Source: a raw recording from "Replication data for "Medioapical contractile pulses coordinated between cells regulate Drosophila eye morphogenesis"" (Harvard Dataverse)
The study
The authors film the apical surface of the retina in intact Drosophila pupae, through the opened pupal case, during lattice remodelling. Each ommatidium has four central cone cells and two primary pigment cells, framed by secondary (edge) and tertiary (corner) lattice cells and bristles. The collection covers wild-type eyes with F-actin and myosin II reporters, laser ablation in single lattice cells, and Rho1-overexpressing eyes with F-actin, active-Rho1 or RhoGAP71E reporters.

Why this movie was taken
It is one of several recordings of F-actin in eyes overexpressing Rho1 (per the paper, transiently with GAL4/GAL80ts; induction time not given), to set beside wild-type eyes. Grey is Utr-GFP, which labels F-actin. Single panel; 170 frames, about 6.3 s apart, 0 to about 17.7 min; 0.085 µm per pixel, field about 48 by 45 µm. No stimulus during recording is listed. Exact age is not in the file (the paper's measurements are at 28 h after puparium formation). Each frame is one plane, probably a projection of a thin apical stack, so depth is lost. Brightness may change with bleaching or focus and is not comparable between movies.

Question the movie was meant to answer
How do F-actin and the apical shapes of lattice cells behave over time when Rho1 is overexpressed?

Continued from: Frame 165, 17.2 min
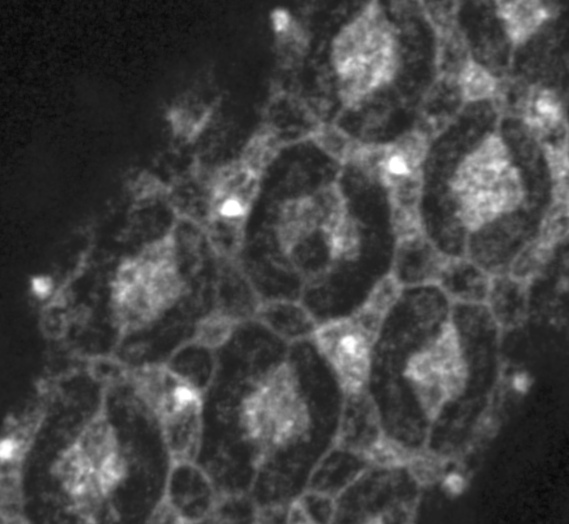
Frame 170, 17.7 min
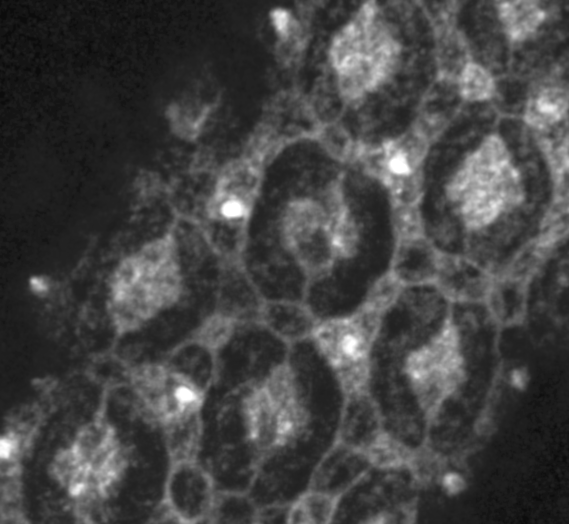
Lattice and cone cells are still cycling as the recording ends. Below the lower ommatidium, a small cell gains medial F-actin from about 17.3 min, and the strip below the adjacent bristle fills too. Between the central ommatidium's two interior neighbours, a rimmed lattice cell fills only in part: meshwork spreads over much of its apex by 17.7 min, but actin-poor patches remain. The dark corner apex between the marginward and lower ommatidia has stopped widening and stays open and actin-poor, holding its relaxed state.

The central ommatidium's lower cone cell, actin-poor at 17.2 min, now regains some medial actin as its dark centre shrinks. The lower ommatidium's cone cells instead thin into patchy, streaked meshwork, which may be early disassembly or a local focus shift; the softening rims nearest the margin probably reflect defocus.

Over nearly 18 minutes, excess Rho1 has not abolished reversible actin turnover in these cells. Whether it alters pulse size, duration or coordination requires wild-type comparison.

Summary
The pupal retina holds its ommatidial lattice together while individual cells build and dismantle a medial apical F-actin network inside a more persistent junctional rim. Rho1 could drive building through Dia and tightening through Rok and myosin II, but Utr-GFP reports only F-actin and cannot tell formin-built from branched networks. The lattice cell at the central ommatidium's lower edge shows the cycle: an actin-rich strip at 0 min, a rounded, nearly empty apex at 3.6–4.4 min, a filled strip by 5.6 min, and a rimmed, dimmer apex again at the end. Nearby lattice cells were often in opposite states, which fits either stretching by contracting neighbours or independent pulses. Cone cells also lost and regained medial actin, usually singly (6.1–9.8 and 11.3–15.5 min), but nearly together in the central ommatidium at 15.0–15.7 min, with partial recovery by 17.7 min. No tearing was evident; neighbour exchange was not tracked. Simultaneous fading and recovery near the margin reflects focus, and the field-wide jumps at 4.4 and 14.3 min are refocusing steps, perhaps with short pauses.

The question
The movie answers partly. Under Rho1 overexpression, many lattice cells alternate between actin-filled, often narrow apices and rounded, actin-poor apices with retained rims, over roughly one to several minutes and out of step. The lower-edge cell at 0.0, 4.3, 7.9 and 17.7 min shows this best; the corner cell at 7.9–9.0 min fills and narrows together, from about 3.6 to 3.0 µm across. Excess Rho1 therefore neither locked these cells in contraction nor abolished actin turnover. Set beside two wild-type recordings, lattice F-actin swings were larger in this eye and a second Rho1 eye: about 0.37–0.45 of the mean level above primary cells, against 0.20–0.28. Their persistence overlapped (half-decay about 0.9–1.2 against 0.7–1.1 min), so longer pulses are not shown. With two eyes each and differing brightness, age and depth uncontrolled, the larger swings are suggestive only. Rho1 level, its activity and myosin are unseen, and apical areas were not compared between genotypes.

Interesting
1. Cone cells cycle too. A patch of the cone cluster fell below about a third of cluster level in 7 of 10 ommatidia in the two Rho1 eyes, but in 5 of 23 in the two wild-type eyes, where near-complete clearing was seen once. Single-cell clearing beside dense partners (7.9 and 13.6 min) suggests cell-autonomous control. I am confident of the losses and moderately that excess Rho1 makes them commoner; Rho1 overexpression restricted to lattice or cone cells would test this.

2. Actin level and apical area can separate. The cell under the marginward bristle more than doubled its medial actin between 1.9 and 3.0 min with modest shrinkage, and an actin-poor cone cell shrank modestly at 16.5–17.2 min; in the corner cell the two changed together. Myosin tension may vary independently of F-actin, or neighbours may deform a passive cell. My confidence is low to moderate; dual imaging of F-actin and myosin, with area cross-correlation and ablation of a neighbour, would separate these.

3. Some lattice apices become exceptionally dark beside bristles (6.7 and 9.0 min), then recover, and similar dark apices appear in the second Rho1 eye. Weakened cortex may let the membrane bulge out of the imaged slice, or F-actin may simply be lost. My confidence in bulging is low; z-stacks with a membrane marker would decide.

